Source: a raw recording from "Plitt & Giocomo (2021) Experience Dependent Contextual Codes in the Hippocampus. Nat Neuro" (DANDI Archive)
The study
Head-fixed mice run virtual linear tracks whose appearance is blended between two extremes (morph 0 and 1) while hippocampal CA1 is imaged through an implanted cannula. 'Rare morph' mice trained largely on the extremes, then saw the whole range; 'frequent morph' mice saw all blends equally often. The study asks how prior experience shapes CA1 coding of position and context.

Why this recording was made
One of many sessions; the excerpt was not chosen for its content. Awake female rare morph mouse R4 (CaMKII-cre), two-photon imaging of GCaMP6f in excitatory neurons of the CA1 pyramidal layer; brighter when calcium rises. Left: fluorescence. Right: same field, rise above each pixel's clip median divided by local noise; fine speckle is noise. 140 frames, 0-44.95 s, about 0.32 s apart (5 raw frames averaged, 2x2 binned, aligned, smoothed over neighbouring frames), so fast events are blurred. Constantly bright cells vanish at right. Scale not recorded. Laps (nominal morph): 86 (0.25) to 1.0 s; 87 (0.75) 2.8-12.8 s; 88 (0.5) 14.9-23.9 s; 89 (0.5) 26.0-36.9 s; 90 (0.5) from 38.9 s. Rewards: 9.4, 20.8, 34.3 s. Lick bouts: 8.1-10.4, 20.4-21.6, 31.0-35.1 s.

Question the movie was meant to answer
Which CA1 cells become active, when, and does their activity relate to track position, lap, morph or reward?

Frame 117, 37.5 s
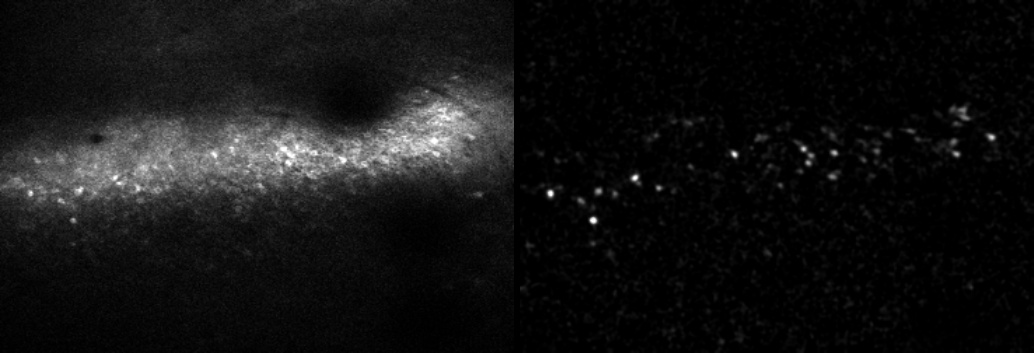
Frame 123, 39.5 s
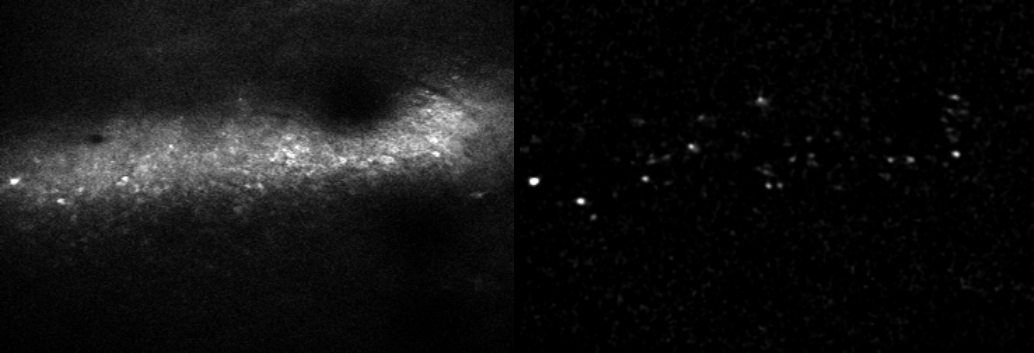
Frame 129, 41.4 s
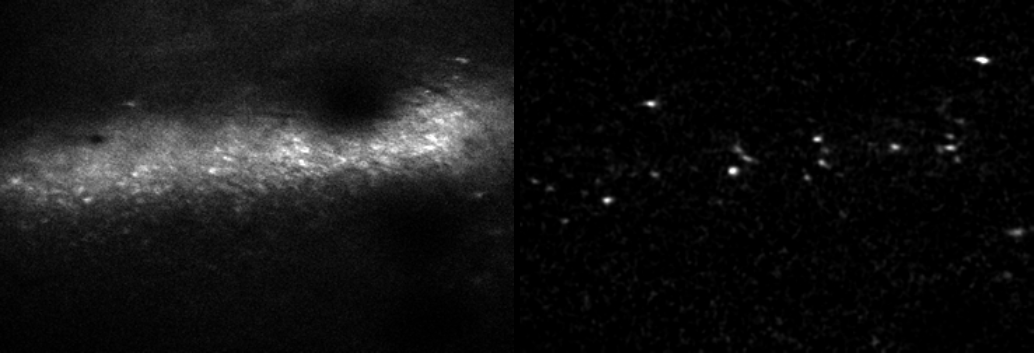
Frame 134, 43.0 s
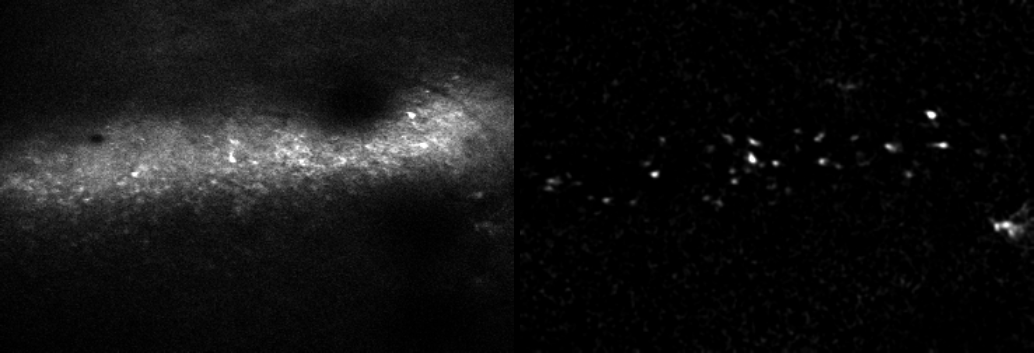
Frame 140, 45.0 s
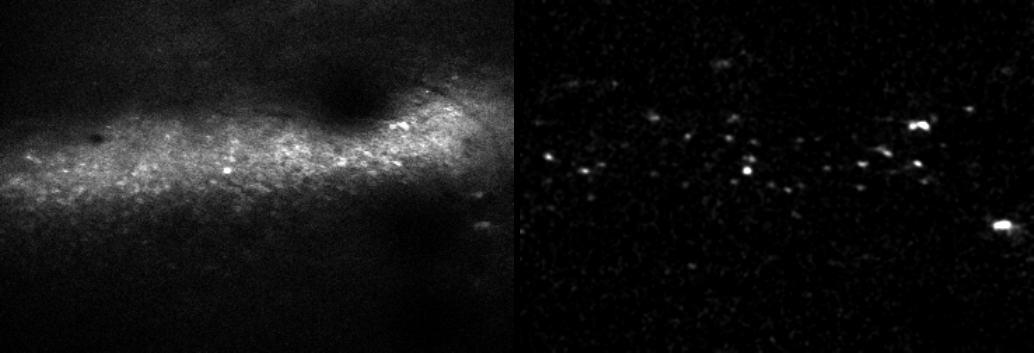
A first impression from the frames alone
CA1 abandons the shared place sequence part-way through a lap. Frames and measurements in the notes: lap 90 opens with the cells of laps 87-89, and similarity to lap 89 at the same positions is still 0.66 at 41.7 s. By 43.0 s it is 0.05-0.18 with every earlier lap. Nine of ten sites active at 200-300 cm in laps 87-89 stay near baseline, while previously weak or silent cells are bright. The fixed tissue structure does not change, so lost focus is unlikely. Inference: at the ambiguous morph, CA1 may settle on one stored map only after entering the track, or switch maps in mid-lap. Running slowed just before the break, so the cause is open.

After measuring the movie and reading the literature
Hippocampal place sequence is replaced partway through a lap
On one lap out of four recorded in a mouse on a virtual track, the hippocampus began with the same sequence of active neurons as on the three laps before, but from about a third of the way along replaced it with a different set of neurons, for a reason this clip cannot settle.

What cannot be tested comes first: the second ensemble cannot be named. The clip has no morph 0 or 1 lap, and templates borrowed from another session of this mouse failed their positive control, although the tissue registers well. The delivered wall values are not in the record, and the source paper could not be opened.

What is seen is one event. On laps 87, 88 and 89 CA1 ran nearly the same sequence, although the nominal blend went from 0.75 to 0.5; similarity stayed at 0.52-0.79 to 330 cm. Lap 90, again 0.5, starts as a fourth copy (0.72-0.74 at 20-80 cm), departs from about 100-140 cm, and at 250-302 cm is at 0.02-0.05, inside the shuffled range.

Single sites agree. Of 12 sites dependable at 250-301 cm on all three laps, none fires on lap 90. Treated alike, laps 87-89 each have 3-6 sites of 25-27 that no other lap shares at 200-302 cm; lap 90 has 28 of 34. Twenty are strictly new and come on one after another from 128 to 266 cm. This could be another place sequence, but each site is seen once, and unrelated cells would be staggered too.

Inactive tissue is unchanged, no other position or time matches, and another pair of laps holds to its clip's end. Averaging can turn a step into a ramp; it cannot delete or add these cells. The observation is confirmed, corrected to a graded change over 2-3 s. Replacement is not total: lap 89 still matches at 140-200 cm.

The interpretation goes further. Slowing coincides with the onset. At matched speed the difference remains (0.71, n=9 frames, v 0.04, n=4), so current speed is not enough, but slowing as a trigger is untested. Other movies cut both ways. One of five repeats it clearly: R2 laps 113/114, both 0.5, share start and end but no active cell at 150-205 cm, though which lap changed is unknown. Two show partial loss, one of them between two morph 1 laps, so a link to ambiguity is not supported. Two are uninformative.

The nearest paper opened is PMC9715626, spontaneous transient recall of another map in rat CA3. What is left as new is one sustained case in mouse CA1, with map identity and cause open. Same-session templates, delivered wall values and more laps would decide it.

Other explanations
1. Focus or field shift: against, structure, shift and brightness unchanged and early cells kept; 0.03.
2. Position or lag error: against, best match at any position at most 0.27 after 43 s; 0.03.
3. Slowing: for, speed falls from ~64 to ~41 cm/s at 100-130 cm as similarity begins to fall. Against it as a simple effect of current speed: at a matched 50-57 cm/s, laps 87-89 have median r 0.71 (n=9 frames) and lap 90 beyond 200 cm 0.04 (n=4). Speeds are interpolated and frames few; slowing as a trigger stays untested; 0.1.
4. Shared opening that always splits later: for, 0-v-1 similarity 0.19-0.36 in the first bin of three movies; against, in R4's other session it is 0.10 at 45 cm and 0.01 at 75 cm, where lap 90 is still 0.70-0.73. Codes changed between sessions, so not excluded; 0.2.
5. Ordinary lap-to-lap unreliability: for, laps 49/50 (both morph 1) also fall, and R5's three morph 0 laps hardly correlate at all. Against here, 28/34 unique sites v 3-6 of 25-27 on the other laps; 0.05. It does weaken the link to ambiguity.
6. Processing: binning, 5-frame averaging and 1-2-1 smoothing blur a step into a ramp and could hide its true abruptness, but they act alike on all laps and cannot remove 12 cells or add 28. The median baseline is common to all laps. The right panel is derived from the same data, so its agreement is not independent. Clip end: laps 112/115 hold ~0.45 to theirs. The excerpt does hide how often this happens and what follows; 0.02.
(Figures for 3-4 are triggers and sit inside the 0.9.)

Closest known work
Nearest: PMC9715626 (passages read): rat CA3 spontaneously and transiently expresses a stored out-of-context map during theta exploration, increased by prior teleportation. Same: a change of map without a cue change at that moment. Differs: transient, CA3, both maps known. Left as new: 1 sustained case (>=2 s, >100 cm) in mouse CA1 on a blended track, second map unidentified.
PMC5575492 (passages read): model of Jezek et al. 2011 flickering; after a cue switch CA3 alternates for seconds before settling; predicts that morphed environments shape flicker. Differs: abrupt cue switch, theta-scale alternation.
PMC7282808 (passages read): remapping as hidden-state inference, with map switching at points of uncertainty; cites the Plitt & Giocomo preprint; no such within-lap data in the passages read.
PMC4046921 (passages read): CA3 attractor model, abrupt or gradual across morphs, not within a lap.
PMC13092332 (passages read): cites the source paper; nothing within a lap in the passages read.

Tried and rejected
- Cross-session template decode of lap 90: positive control failed, uninformative.
- Rescue by lag, other positions or earlier times, including the 1 s of lap 86: no match. Lap 86 (0.25) is uncorrelated with laps 87-88 at 405-435 cm (-0.06 to 0.05) and weakly correlated with lap 89 (0.21, 0.09); lap 90 is cut before those positions.
- Late 0.5 laps of R2 on the morph 0 map: neither lap 113 nor 114 matches 112 or 115 (-0.11 to 0.05).
- Right-edge processes as the driver: no effect when excluded.
- Focus loss and current speed alone: rejected.
- Ambiguity-specific claim: not supported.
- My own first list of 27 late sites began at 100 cm; 3 of the 27 had fired at 90-200 cm earlier, so I now use the 20 strictly new sites.

